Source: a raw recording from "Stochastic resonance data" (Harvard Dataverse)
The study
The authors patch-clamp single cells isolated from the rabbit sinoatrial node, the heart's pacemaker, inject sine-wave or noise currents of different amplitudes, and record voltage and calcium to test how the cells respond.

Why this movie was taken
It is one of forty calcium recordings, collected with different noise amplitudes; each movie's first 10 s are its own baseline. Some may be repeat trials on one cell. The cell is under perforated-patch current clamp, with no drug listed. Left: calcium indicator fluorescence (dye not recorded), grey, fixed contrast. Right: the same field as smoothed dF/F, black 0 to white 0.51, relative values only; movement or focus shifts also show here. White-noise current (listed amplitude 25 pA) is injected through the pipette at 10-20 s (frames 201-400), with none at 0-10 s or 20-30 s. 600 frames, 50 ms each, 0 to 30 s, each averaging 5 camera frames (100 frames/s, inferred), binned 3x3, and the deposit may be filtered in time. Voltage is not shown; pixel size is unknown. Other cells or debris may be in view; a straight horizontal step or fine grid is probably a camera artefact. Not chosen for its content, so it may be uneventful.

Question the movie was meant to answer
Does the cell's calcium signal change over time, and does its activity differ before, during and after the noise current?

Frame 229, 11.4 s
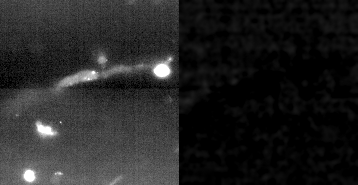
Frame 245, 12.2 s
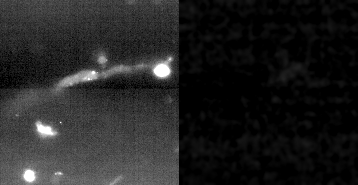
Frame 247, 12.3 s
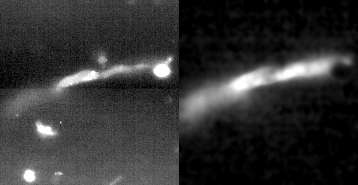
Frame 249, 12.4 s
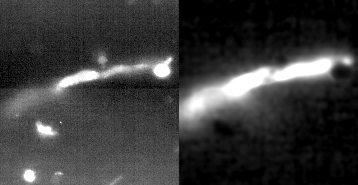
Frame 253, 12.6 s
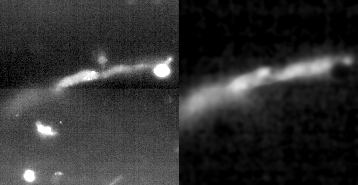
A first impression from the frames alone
The cell gives weak, near-simultaneous calcium rises along most of its length during the noise without completing a beat. Seen: at these times the extension, middle and arm brighten within one or two frames, reach roughly a tenth of the 12.3 s beat or less, and fade in about 100-150 ms. The notes found no matching rise in nearby bodies. The 10.55 s event precedes the beat, so calcium loaded by the beat cannot explain it. Known: ryanodine receptor clusters that fire independently should not light up together along a long cell, whereas membrane voltage is nearly uniform along it. Inference: these may be failed or very small depolarisations that open some L-type channels and recruit little store release, a graded output between silence and a beat. No comparably clear event was found before or after the noise. The events are weak and were picked by eye in a movie with sway and illumination jumps.

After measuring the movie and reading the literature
Injected noise triggers small cell-wide calcium rises
In one quiet heart pacemaker cell, five brief calcium rises at about a tenth of a beat or less ran along the imaged cell only while random current was injected, and four of the five coincide with a rise or beat in at least one of three other mostly quiet recordings, which suggests but does not prove that the current drives them.

Untested first: voltage, injected current and drugs were unavailable, so the cause is inferred.

The cell is silent for 10 s, beats once at 12.3 s during the noise current, and is silent afterwards. The first reader saw five weak brightenings along it during the noise. All five are there. After fitting out motion, focus and independent flicker of the camera halves, extension, middle and arm peak together at 10.6, 15.6, 16.0, 18.65 and 19.3 s; none does in the 20 s without current. Each is about 5-10% of the beat's plateau and peaks within about a frame everywhere. Three of five have the beat's spatial shape; those at 15.6 and 16.0 s are left-weighted, less convincing, and not beyond quiet frames in uncorrected maps. The fluctuation between events is also larger and more coherent during noise, so the five are crests rather than a separate class. Frame averaging limits timing to 50 ms but could not create rises confined to the cell and to the noise.

The reader proposed failed or small depolarisations. If the current drives the rises and the same waveform was replayed, they should recur at the same times in other recordings. With beats masked, upstrokes in four mostly quiet recordings align: 6 of 6 pairs positive, group p=0.0002, and p=0.0012 without the strongest partner. Baselines (p=0.84) and background (p=0.27) do not align. Four of the five events match a rise or beat in at least one of the three other quiet recordings, 8 of 15 comparisons against about 2.5 expected; the 16.0 s event matches none.

Against this: I chose the test after noticing coincident times; several pairs lose significance when beats are left in or the upstroke cap is removed; 577 and 605, which beat often, match no better than chance. Movie 588 repeats the phenomenon strongly at 50 pA and 573 weakly; 612 has no over-threshold rise in noise and one in baseline, and 588 has one in baseline, so such rises are not exclusive to noise across cells. Current drive is therefore likely, about 80%. L-type entry, store release, and subthreshold depolarisation versus very small action potentials are not separated.

The nearest paper is the source preprint, which already reports that noise increases coupled subthreshold voltage and calcium fluctuations in dormant cells and enriches large local releases. The finding is real but is the authors' own point. What remains is the agreement of calcium timing between different cells, which I did not find in the text I read; supplements and figures were not seen.

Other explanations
1. Sway, focus or illumination artefact (about 4%). For: half-frame flicker is real and references move slightly at three events. Against: survives the fit, displaced templates flat, no background alignment between movies.

2. Spontaneous synchronised calcium release independent of the current (about 12%). For: cell-wide rises without current occur in 612 (1.2 s) and 588 (0.88 s), and locally starting, spreading ones in 577 after noise. Against: 0 in this cell's 20 s without noise; alignment between recordings.

3. Store loading by the beat (about 2% as sole cause). For: four of five follow it. Against: 10.6 s precedes it; 18.65/19.3 s are over 6 s later. It may enlarge later events.

4. Very small action potentials instead of subthreshold depolarisation: still current-driven, inseparable without voltage.

5. Current-triggered release that recruits neighbours by calcium-induced release and Na/Ca exchange (the paper's coupled-clock view): compatible, and likely for the uneven 15.6 and 16.0 s events.

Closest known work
PMC13174630 (opened; source, nearest): same cells, stimulus and phenomenon, with voltage. Left over: in the text read, no comparison of event times between cells and no size of single cell-wide events relative to a beat.

PMC8063038 (opened, passages): dormant guinea-pig cells; cAMP/beta-adrenergic stimulation enlarges and synchronises local releases, with small APs before regular firing. Same graded step; different trigger and species.

PMC9780451 (opened, passages): model in which dormant cells' local releases become subthreshold voltage oscillations that are summed by another cell; no injected noise or imaging.

PMC8997967 (search opening only): Cav1.3 in awakening dormant mouse cells; bears on the untested L-type idea.

PMC9059386 (search opening only): biological noise in pacemaking.

A search for frozen-noise reproducibility in pacemaker cells found nothing closer.

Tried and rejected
Exact duplicate frames: none; no odd-even pairing. Motion, focus, illumination and camera-half flicker as sole source. Whole-signal alignment with beats and no rectification: 575-573 r 0.07, 573-588 r 0.16, not significant. Uncapped upstrokes: 573-588 r 0.89 is driven by their shared beat time, so it was discounted and beats were masked. Alignment of events with 577 and 605: no better than chance.

Data handling: each frame averages 5 camera frames, and the deposit may be time-filtered; this can hide propagation faster than 50 ms and blur brief events, but cannot create rises confined to the cell and the noise epoch. The dF/F panel was not used for measurement. Out-of-focus light in widefield could make a local event look broader, chiefly in the extension, but not span the whole cell.

